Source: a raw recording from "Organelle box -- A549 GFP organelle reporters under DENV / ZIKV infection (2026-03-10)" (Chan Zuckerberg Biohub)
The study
Live A549 human lung adenocarcinoma cells, each well carrying one GFP-tagged organelle marker, were imaged in 3D every 6 h on a spinning-disk confocal, in two uninfected wells, a Dengue-virus well and a Zika-virus well.

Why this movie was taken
It is one field of the uninfected control (well B3), one of 31 control fields with this marker, for comparison with 16 Dengue and 15 Zika fields; nobody chose it for what it shows. Left: GFP-tagged ACTB, a marker for the actin cytoskeleton, as a maximum projection that may not span the cells' whole depth, shown with gamma 0.7 and fixed contrast; the brightest parts can saturate. Right: label-free phase of the same field, one plane, reconstructed from brightfield. Predicted nucleus and membrane channels are not shown. Only 4 frames, at 0, 6, 12 and 18 h after the first; filming began a few hours after virus was added to the infected wells. Scale 0.353 µm per pixel. Cells can move, divide or detach unseen between frames. No correction for bleaching, drift or focus. Fields of one well may overlap and are not independent replicates.

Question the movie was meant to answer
Without virus, what do cell shape, cell number and arrangement, and the GFP-ACTB signal do over 18 h, as a baseline for the infected wells?

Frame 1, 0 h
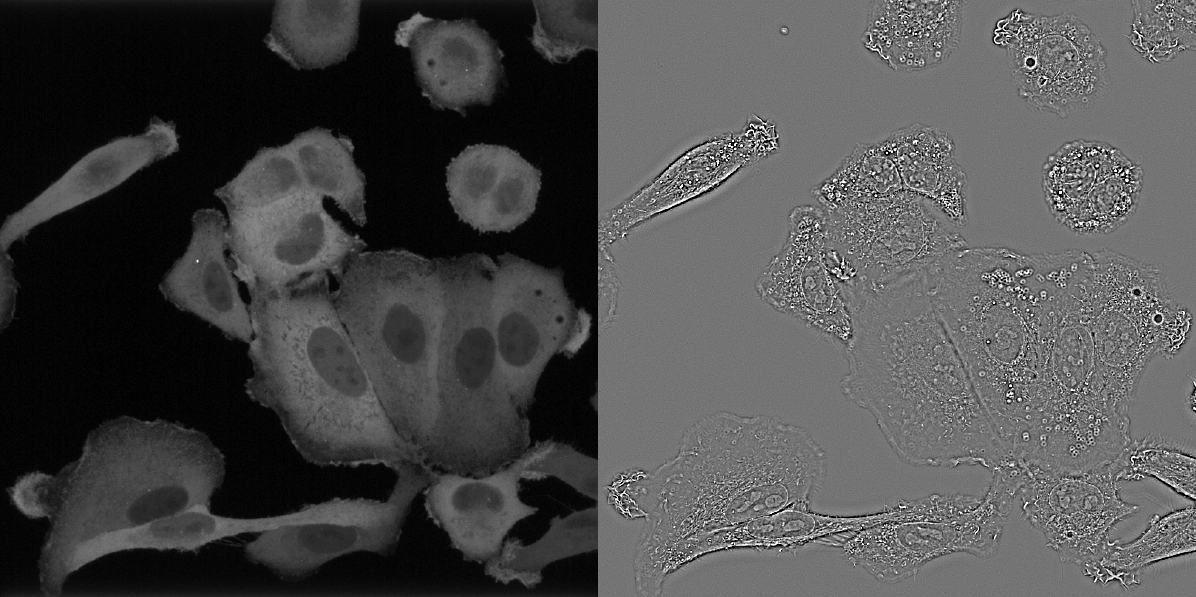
These A549 lung carcinoma cells keep actin in two exchanging pools: soluble monomers, and filaments that push the edge forward, tension the cortex and brace cell contacts. GFP-ACTB joins both, so diffuse signal reports mostly unpolymerised or unresolved actin, while bright rims and folds suggest filament-rich edges, though overlapping membrane also brightens a projection. The experiment sets the uninfected baseline: how far cells move, divide and remodel actin in 18 h without virus.

The culture is now sparse and adherent, with a central island of broad, flat cells touching along narrow seams and open substrate around them. Cytoplasmic haze dominates and few stress fibres are resolved. Fine spikes fringe free edges, and several cells, inside and outside the island, carry one crumpled, bright ruffle. On the elongated cell at the left the ruffle caps one end; this could be its leading edge, but one frame gives no direction. Nuclei are dimmer than cytoplasm, consistent with the active export of actin by exportin-6 (PMC6694222). Small elongated gaps around one large nucleus are probably mitochondria excluding the label, and round gaps elsewhere vesicles or droplets. Haze differs between neighbours, probably through expression level and cell thickness. The compact round cell holds two nuclei, and two others sit side by side atop the island; either could be recent division, but the round cell may simply be binucleate.

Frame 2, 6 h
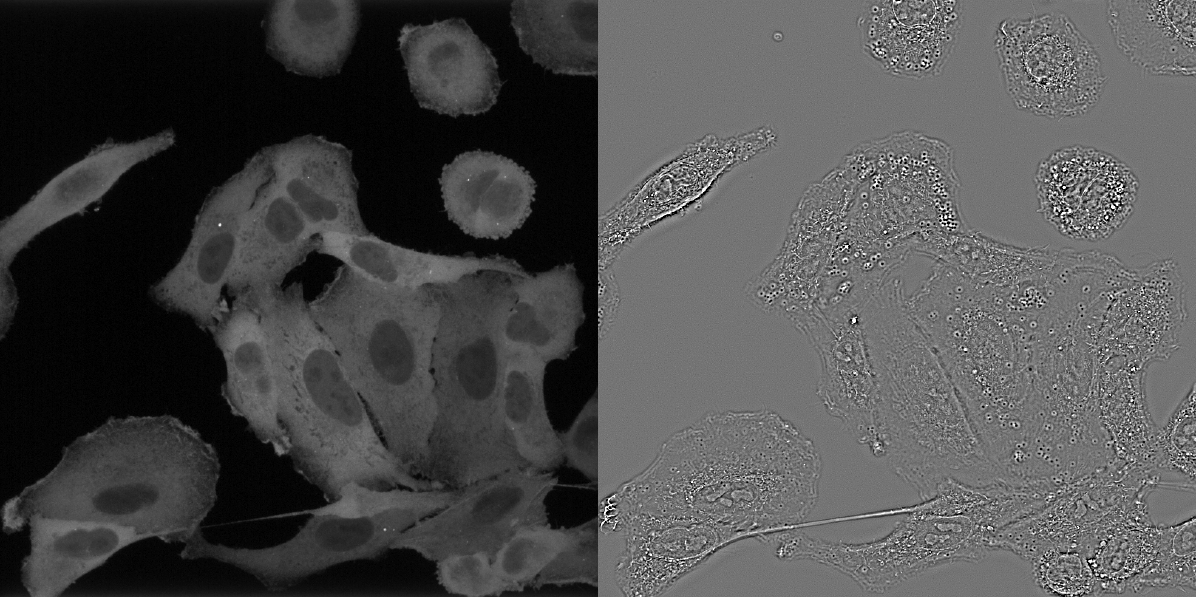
The uninfected cells are rearranging actively while keeping contact. The island's broad central cells largely hold their places, but smaller cells have reshuffled around them: a bright, elongated cell now stretches along their upper border, and a compact cell lies against the left flank. On the right flank, two smaller adjoining cells of similar haze, with lobed nuclei, occupy the place of one cell with a single oval nucleus. They are probably its daughters, though no mitosis was caught. The island's nuclei rise from about eight to ten, through division, immigration or both. Small openings have appeared along the seams beside the broad cells, with actin-rich material spanning between them, and a wider one lies below the upper group, probably as neighbours pull locally on adhesions.

Most of the crumpled ruffles have shrunk or gone. Below, a long cell process has thinned into a taut strand between separated cells, probably a retracting tail or tether. The left elongated cell has lost its ruffle without advancing that tip, and its nucleus has shifted about 7 µm away from it, weakening the leading-edge reading. The round cell still holds two nuclei with no visible cleavage, favouring binucleation over recent division. Diffuse GFP-ACTB still dominates, with no obvious shift to stress fibres.

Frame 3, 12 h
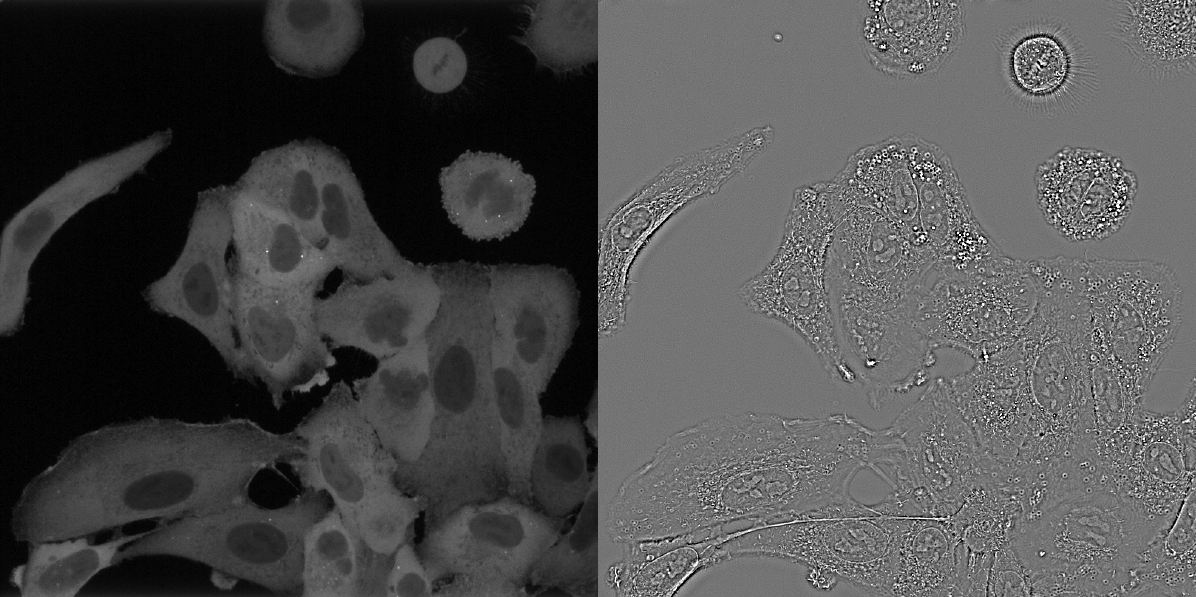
The culture is now visibly proliferating. The spread cell at the upper right, or one replacing it, has rounded up in mitosis: a narrow bar excludes GFP-ACTB at its centre, consistent with a metaphase plate, and fine retraction fibres radiate to the substrate. Known from other work, such fibres keep a memory of the interphase shape (PMC7614879), while a contractile actomyosin cortex and internal pressure round the cell (PMC4148660). Its brighter, even haze probably reflects thickness rather than more actin. The cell in the nearby corner may be entering mitosis too: its margin has drawn in, leaving retraction fibres, and the clear nuclear shadow it had at 6 h has gone, although the field edge cuts it off.

Within the island, two smaller adjoining cells with similarly lobed nuclei occupy the place of one broad cell, probably recent daughters whose nuclei are still reshaping, though neither division nor ancestry was seen. The sheet has also opened: a bright ruffled edge borders a new gap. The lower-left cell has lengthened to meet the island, with thin strands across the hole beside it, so contacts are lost and gained together. Phase still shows a long, taut strand below, so this link probably lasts hours as a tether rather than retracting at once. The left elongated cell's nucleus has moved a further 24 µm or so away from its fixed tip, so that tip now looks like a trailing end. The persistently paired nuclei of the round cell further support binucleation.

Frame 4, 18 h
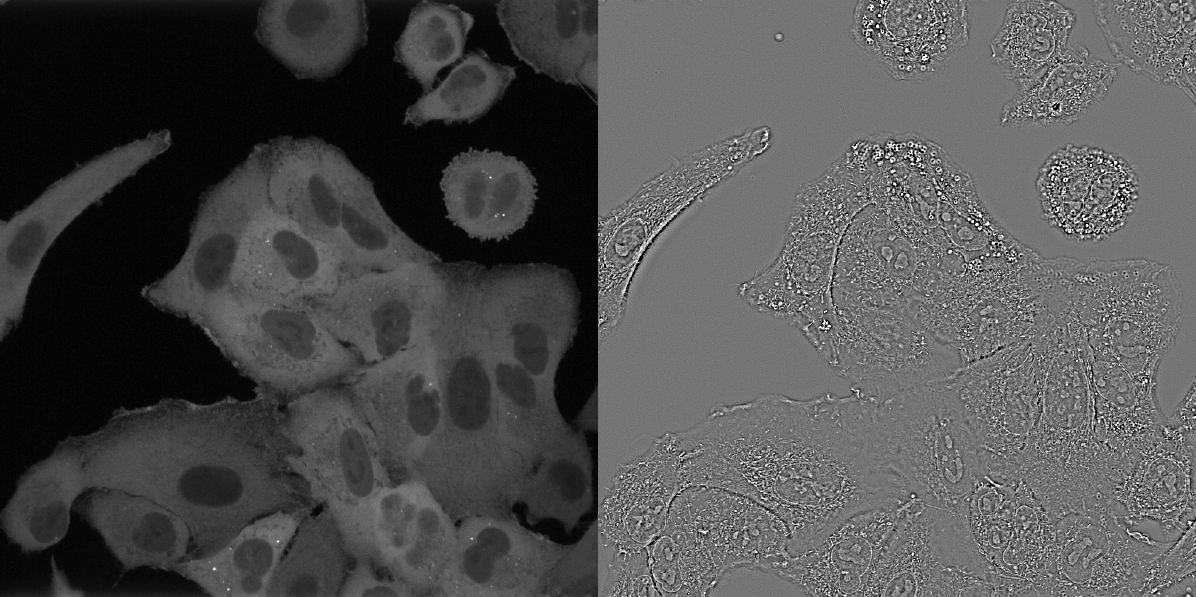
The uninfected cells have completed a division and resealed the sheet. Where the metaphase cell stood, two smaller, flattened cells lie side by side, each with one lobed nucleus and a spreading edge. They are almost certainly its daughters, so the passage from metaphase to re-adhesion took less than six hours here. Their brighter haze probably reflects remaining thickness. The corner cell has also flattened again, and two nuclei now lie together where one was seen before, probably a second division, with or without cleavage.

The island's gaps have nearly all closed: the ruffled border has given way to broad cytoplasm meeting its neighbours, leaving only slits and thin, ragged seams. Protrusion by branched actin, followed by new adhesions, would explain this, although cells may partly overlap. The 12 h opening was therefore transient remodelling. One apparent gap at the lower-left margin is not empty: phase shows a nucleus and granular cytoplasm where GFP-ACTB is absent, so some cells here do not visibly express the marker.

Of the island's two lobed nuclei, the upper has smoothed, but the lower keeps distinct lobes. Lobing in the new daughters suggests that it follows ordinary division here, so slow nuclear reshaping could explain both, though faulty reassembly remains possible. Below, several nuclear bodies crowd together, in one multinucleate cell or in overlapping cells, so nuclear irregularity occurs without virus. The round binucleate cell persists, and GFP-ACTB remains mostly diffuse.

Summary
A549 cells draw on a shared actin pool to push out edges, pull on neighbours and round up for division. Because GFP-ACTB labels both monomers and filaments, its diffuse haze cannot by itself show how much actin is polymerised.

At 0 h, spread cells formed a loose island with open substrate around it, and several carried ruffled ends. By 6 h most of these ruffles had gone, smaller cells had reshuffled around the broad cells, one flank cell had probably divided, and a taut strand linked separated cells below. At 12 h, one cell outside the island was in mitosis, held by retraction fibres, and a corner cell had probably begun; gaps opened in the sheet and the lower-left cell extended to meet it. By 18 h, two flattened cells had replaced the mitotic cell, the corner cell held two nuclei, and broad cytoplasm had closed most gaps. Branched-actin protrusion and renewed adhesion probably drove this closure. The left elongated cell kept its once-ruffled tip in place while its nucleus travelled about 35 µm away from it, so the ruffle did not mark its lasting direction.

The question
This field answers the question partly. Without virus, cells stay adherent, change shape and exchange neighbours (all frames), and the sheet becomes more continuous by 18 h. Visible nuclei rise from about 19 to 23, 26 and 31, give or take two where cells overlap or are cut by the edge, and GFP-positive area from 48 to 61% of the field. One division is well supported (12 and 18 h) and three more are probable (right flank by 6 h, island by 12 h, corner by 18 h), but immigration may also contribute, and unseen deaths or departures cannot be excluded. Mean GFP-ACTB per cell area varies by only about 10%, with changing ruffles and no clear shift to stress fibres. Three other control fields also gain cell area, by about a third to a half, at nearly steady mean signal. Remaining brightness differences are uninterpretable given thickness, expression, bleaching and focus, and at least one cell lacks visible marker, so dark ground needs checking in phase. Six-hour sampling hides migration paths and most mitoses. One field cannot define the baseline or show a viral effect.

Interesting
1. Bright, crumpled ruffles mark several cells at 0 h, are much reduced by 6 h and nearly absent by 18 h. Recent handling or fresh medium is one explanation, but three other control fields show no common fall: one keeps many ruffles throughout, and two have few at 0 h and more later. Crowding, which removes free edges, or chance bursts of ruffling fit better. The decline here is fairly clear, the cause speculative. Minute-scale imaging at fixed densities, after mock handling and with a Rac inhibitor, would separate these.

2. The round cell keeps paired nuclei and a spiky margin for 18 h, hardly spreading or moving. Failed cytokinesis followed by arrest is possible. Binucleation is likely, arrest a guess. Membrane imaging would exclude two apposed cells; DNA content, p21 staining and longer tracking would test arrest.

3. Lobed nuclei appear in pairs of small neighbouring cells at 6 and 12 h, and in the daughters of the mitotic cell at 18 h. Some smooth over later frames and some keep lobes. Slow reshaping after ordinary mitosis is the simpler reading; segregation or reassembly errors could explain the persistent lobes, with moderate confidence in the shapes and low confidence in the cause. Histone and lamin imaging every few minutes through mitosis would test it.

